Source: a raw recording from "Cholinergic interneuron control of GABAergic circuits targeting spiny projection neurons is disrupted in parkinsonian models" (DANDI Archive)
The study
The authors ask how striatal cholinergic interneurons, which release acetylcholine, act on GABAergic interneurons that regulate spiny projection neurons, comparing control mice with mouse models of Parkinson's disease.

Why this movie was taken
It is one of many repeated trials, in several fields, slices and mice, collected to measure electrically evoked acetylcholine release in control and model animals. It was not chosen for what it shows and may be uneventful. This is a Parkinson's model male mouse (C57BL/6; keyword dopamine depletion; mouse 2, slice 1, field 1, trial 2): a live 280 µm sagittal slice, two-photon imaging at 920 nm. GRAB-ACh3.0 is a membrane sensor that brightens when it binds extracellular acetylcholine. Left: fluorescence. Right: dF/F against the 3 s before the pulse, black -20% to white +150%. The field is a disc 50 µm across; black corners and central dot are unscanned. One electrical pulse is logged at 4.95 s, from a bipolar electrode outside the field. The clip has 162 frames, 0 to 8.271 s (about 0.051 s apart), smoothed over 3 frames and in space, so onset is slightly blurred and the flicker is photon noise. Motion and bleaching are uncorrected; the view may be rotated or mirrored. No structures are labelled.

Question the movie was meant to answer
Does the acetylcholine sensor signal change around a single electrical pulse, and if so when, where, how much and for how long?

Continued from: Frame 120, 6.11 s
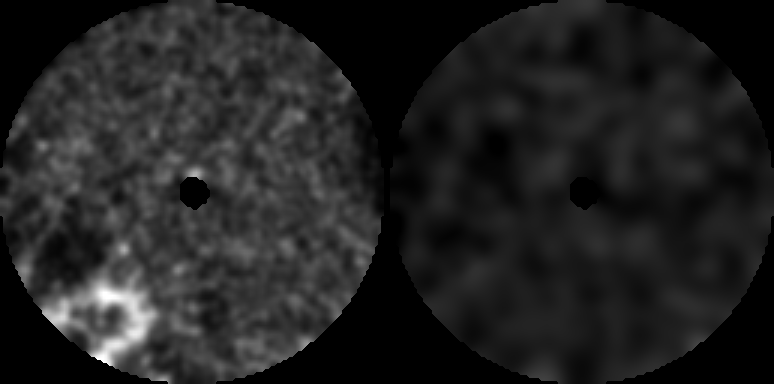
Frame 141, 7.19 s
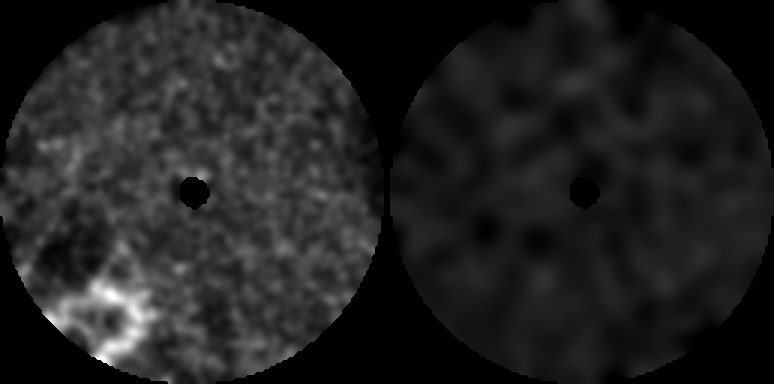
The neuropil stays at rest from 6.11 to 7.19 s, and the cholinergic axons show no second synchronous release in the 2.2 s after the pulse. Average GRAB-ACh3.0 sits about 3% below the reference, within 1% of its level just before the pulse. A weak rise at the field's edge at 6.27 s is gone by 6.47 s, and small dips near the centre and dark round patch at 7.19 s have no counterpart at 6.99 s, so both fit photon noise.

If local cholinergic interneurons paused after the volley, as they can in other work, any return to firing was too weak or too scattered to register. A rebound as strong as the evoked release should have been seen, because its roughly 0.2 s decay would outlast the gaps between these views. Resting fluorescence has now lost about 12% since the start, mostly in the first two seconds and before the pulse. The sensor-rich cell has dimmed by a similar fraction although it hardly sensed the pulse, so bleaching rather than falling acetylcholine is the likely cause. The pulse left no step in this baseline, so nothing suggests lasting tissue damage. The cell keeps its rim and shows no response.

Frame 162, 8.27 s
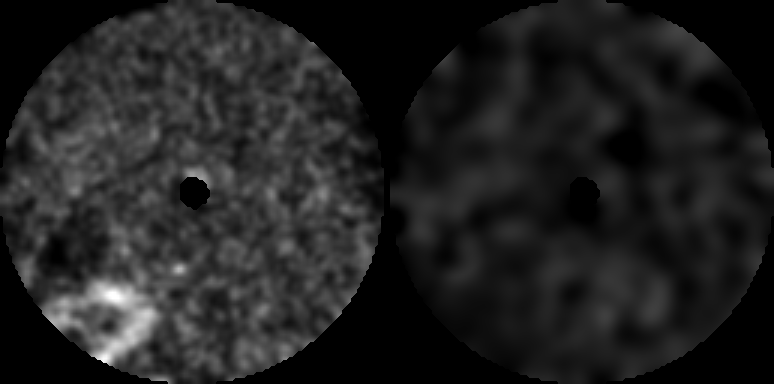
The neuropil stays at rest to the end of the recording, and the cholinergic axons show no second synchronous release in the 3.3 s after the pulse. Average GRAB-ACh3.0 remains near its level just before the pulse. Patchiness grows in the last frame, with dips beside the centre and a weak rise toward the edge, but rises and falls occur together and neither was present at 8.12 s. Smoothing probably has fewer scans to average at the clip's end, so photon noise explains this better than late release.

Over the whole trial, against a resting signal that bleached by about 12%, the tissue gave one brief, nearly field-wide acetylcholine response: it peaked near +65 to 70% within about 0.1 s of the pulse, fell below half by 5.19 s, was within a few percent of rest by 5.50 to 5.75 s and was gone by about 6.06 s. The sensor-rich cell joined in only weakly, at most about +25% over its outline and +10% on its rim, much of which neighbouring neuropil could supply. Whether the axons were excited directly, and whether dopamine loss shaped the release, cannot be judged from this trial alone.

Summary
In striatum, cholinergic axons release acetylcholine and acetylcholinesterase removes it within milliseconds. GRAB-ACh3.0 reports what reaches the membrane, with a lag as it unbinds. Here the neuropil showed no transient until about 4.83 s, so any ongoing firing was too weak or scattered to register. Its resting signal fell slowly, from about +9% at the start to -2% just before the pulse and -3% at the end; neuropil and sensor-rich cell lost similar fractions, as bleaching would do. A faint lift at 4.88 s, probably smoothing of the pulse response, grew to an average of about +30% at 4.93 s (+45 to 55% near the centre), +61% at 4.98 s and a peak near +66% at 5.03 s across nearly the whole neuropil. This fits one synchronous volley in many local axons. The signal fell below half by 5.19 s, was about +10% at 5.39 s, within a few percent of rest by 5.50 to 5.75 s and gone by about 6.06 s, probably through enzymatic clearance and sensor unbinding. No second release followed up to 8.27 s. The sensor-rich cell rose only weakly.

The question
The movie answers this clearly for this trial and field. The sensor signal rose around the 4.95 s pulse (4.88 to 4.98 s), with onset uncertain by about one frame because of smoothing. It involved nearly all the neuropil, but the sensor-rich cell only weakly, peaked near +65 to 70% (5.03 s), decayed with a time constant near 0.2 s (5.09 to 5.39 s) and had ended between 5.75 and 6.06 s, the exact end being blurred by the drifting baseline. The absence of any comparable rise before 4.83 s or after 6.06 s makes a chance fluctuation unlikely. The centre led the edge, but so it did in other recordings, including a control, so scan timing probably explains it. The movie only partly resolves local differences, and it cannot show how the axons were recruited or what dopamine depletion changed.

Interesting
1. The sensor-rich cell reached only about +25% over its outline and +10% on its rim (5.03 s), while neuropil at the same distance from the centre reached +67%. The added light did not scale with the cell's own brightness, so much of it may come from neuropil above, below or touching it. Its sensor may be intracellular, already occupied or unhealthy, or little acetylcholine may reach it. I am fairly sure of the weak response, not the cause. Puff on saturating agonist, then block the sensor with a muscarinic antagonist.

2. The decay looked like one smooth process near 0.2 s, without a clear slow tail. Sensor unbinding sets a floor, but two other fields from this mouse decayed more slowly, near 0.3 s, and acetylcholinesterase inhibition lengthens this sensor's signal in other striatal slices (PMC13449880), so clearance probably contributes. Confidence is moderate. Brief agonist puffs would measure the sensor's own limit, and an esterase inhibitor the share due to clearance.

3. Neuropil between the centre and the dark patch responded more than a band beside the centre, yet stronger places did not fade systematically later. The pattern partly repeated between 4.98 to 5.03 s and 5.24 to 5.34 s, more than quiet frames do, so it is not only noise. Release-site density or unresponsive background may differ. Confidence in the cause is low. Average motion-corrected repeat trials, then stain this field for cholinergic terminals.

